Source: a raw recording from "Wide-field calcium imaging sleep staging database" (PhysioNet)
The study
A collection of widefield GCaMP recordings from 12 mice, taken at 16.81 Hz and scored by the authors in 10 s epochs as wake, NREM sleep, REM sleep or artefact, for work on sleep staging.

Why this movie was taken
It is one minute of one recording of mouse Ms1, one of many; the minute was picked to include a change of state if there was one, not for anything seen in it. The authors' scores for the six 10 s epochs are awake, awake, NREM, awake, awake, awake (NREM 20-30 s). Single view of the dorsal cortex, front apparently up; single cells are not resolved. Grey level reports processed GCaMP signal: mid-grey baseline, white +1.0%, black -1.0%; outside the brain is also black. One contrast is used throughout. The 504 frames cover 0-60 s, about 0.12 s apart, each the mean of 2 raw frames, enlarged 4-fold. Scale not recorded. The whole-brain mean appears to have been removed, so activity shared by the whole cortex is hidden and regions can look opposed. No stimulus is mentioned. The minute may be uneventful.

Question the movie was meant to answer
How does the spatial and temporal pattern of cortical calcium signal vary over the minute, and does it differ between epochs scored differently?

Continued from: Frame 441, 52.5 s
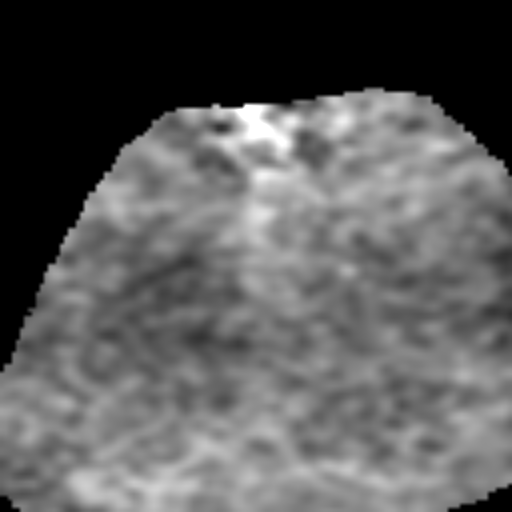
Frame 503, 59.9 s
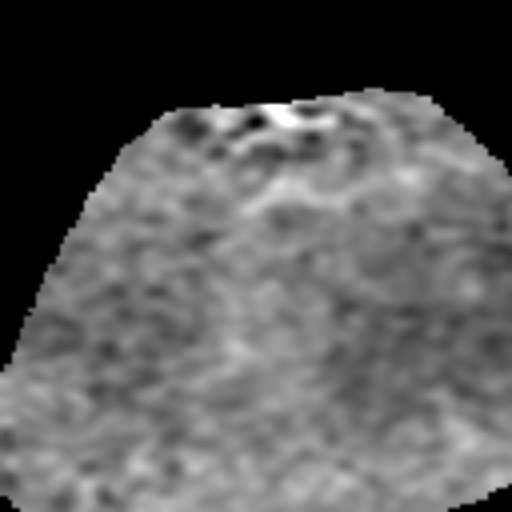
Frontal and motor cortex rebounds from its low state into bilateral surges over several seconds, then returns toward baseline, still under a wake score. Motor cortex first rises on both sides at 53.1-53.2 s, to about 0.4-0.5%. At 53.4-53.6 s this is cut short as sharp bands cross the posterior margin and frontal cortex darkens in one hemisphere, like the events at 4.3 and 14.2 s and probably another small brain displacement. Frontal signal then stays raised mainly in the hemisphere where the low had run backward. By 55.0 s somatosensory cortex is low, more deeply in the opposite hemisphere, and posterolateral cortex in the first rises briefly at 55.5 s. A stronger paired motor band peaks at 56.0-56.2 s and shrinks to two patches by 57.4 s. By 59.9 s the cortex is nearly flat.

Recovering excitability, shared through callosal or thalamic input, could drive this, as could a movement; mean removal may deepen the somatosensory low. The flickering, sharp-edged frontal pole again looks vascular or motion-related.

The surge resembles those at 5.2, 16.9 and 19.3 s (wake) and 22.8 s (NREM). Over the minute, frontal cortex is mostly above the rest until about 23.5 s and mostly below it from 24.5 to 41 s, so a slow reversal falls inside the NREM-scored epoch but long outlasts it. No pattern clearly marks that epoch, though the removed mean could hide one.

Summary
Populations of GCaMP-expressing neurons in the mouse dorsal cortex rise and fall together over several seconds, coupled through callosal, corticocortical and thalamic connections. With the whole-brain mean removed, only differences between areas remain. Waking cortex began near baseline (0 s), then frontal-motor cortex surged repeatedly on both sides (5.0-7.6, 12.4-14.0 and 15.7-20 s), with a short posterior-high reversal at 9.7-10.2 s. In the NREM-scored epoch, frontal-sensorimotor cortex surged once more (22.4-23.0 s) and then dipped twice (24.5-25.2 and 26.4-27.1 s). Paired parietal and medial visual activity followed (28.6 s), before the hemispheres diverged (30.5 s).

From 24.5 s, frontal cortex stayed mostly below posterior cortex until about 41 s, well into wake-scored time. This opposition was greatest at 39.2 s, when both posterior areas reached nearly 0.8%. One hemisphere then recovered from front to back (41.0-44.6 s), a further frontal low moved back into somatosensory cortex (50.0-52.2 s), and motor surges peaked at 53.2 and 56.2 s before the cortex flattened. Brief displacement-like events at 4.3, 14.2 and 53.4 s suggest movements; blood signal may contribute, especially at the frontal midline.

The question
The movie answers partly. The pattern varies on two timescales. Surges, dips and one-sided lows lasting from under a second to several seconds ride on a slower front-back balance. Averaged over the six epochs, frontal minus posterior signal is about +0.2, +0.4, -0.1, -0.5, 0 and +0.05%. The reversal at about 23.8 s falls inside the NREM-scored epoch, but the epoch contains both sides of it and the posterior-high state is strongest in the following wake-scored epoch, so pattern and score do not line up.

Nothing else separates NREM. Its surge and dip are symmetrical, but waking events match them (16.9, 36.4 and 39.1 s), average left-right matching is much the same as in most wake epochs, and sub-two-second fluctuation of the front-back balance is not enhanced. Nothing switches at 20 or 30 s. The displacement-like events all fall in wake-scored time, but there are only three. One NREM epoch, coarse scoring and the removed mean, which would hide global slow waves, prevent a firm negative.

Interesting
1. The cortex changes from front-high to posterior-high at about 23.8 s and stays there for some 17 s. The average map of that period resembles the map during REM sleep in another recording of the same mouse (spatial correlation about 0.8), whereas the map before it is opposed (-0.6). In other mice, cortex divides along this front-back axis, NREM alternates between the two patterns, and waking cortex takes the posterior-high one mainly when drowsy [PMC9653484]. The animal may have been drowsy until about 41 s despite the wake score. I am fairly sure of the reversal and only moderately of its meaning, since any smooth front-back contrast would correlate and blood signal can rival sensor signal in GFP controls [PMC12119086]. EEG, muscle tone and pupil records, with haemodynamic correction, would test it.

2. Lows seem to pass backward over one to three seconds in the same hemisphere (41.0-44.6, 50.0-52.2 s), perhaps infraslow waves of excitability. The first is mainly a staggered recovery; the second enters new cortex and is weakly echoed on the other side. Over the whole minute, somatosensory signal in that hemisphere follows motor signal by about 0.6 s, but no more strongly than chance clearly excludes, and the other hemisphere shows opposition instead. Confidence is low. More events, with the mean restored, would settle it.

3. Paired posterior activity ends at different times in the two hemispheres (28.6-30.5 s, 39.5-40.8 s), and between 36.2 and 39 s one side stays active while the other wanes. A shared subtracted mean cannot create this, so I am fairly sure of the asymmetry. Local excitability or thalamic drive may outlast callosal synchrony. Bilateral electrode recordings, with callosal silencing, could separate the explanations.

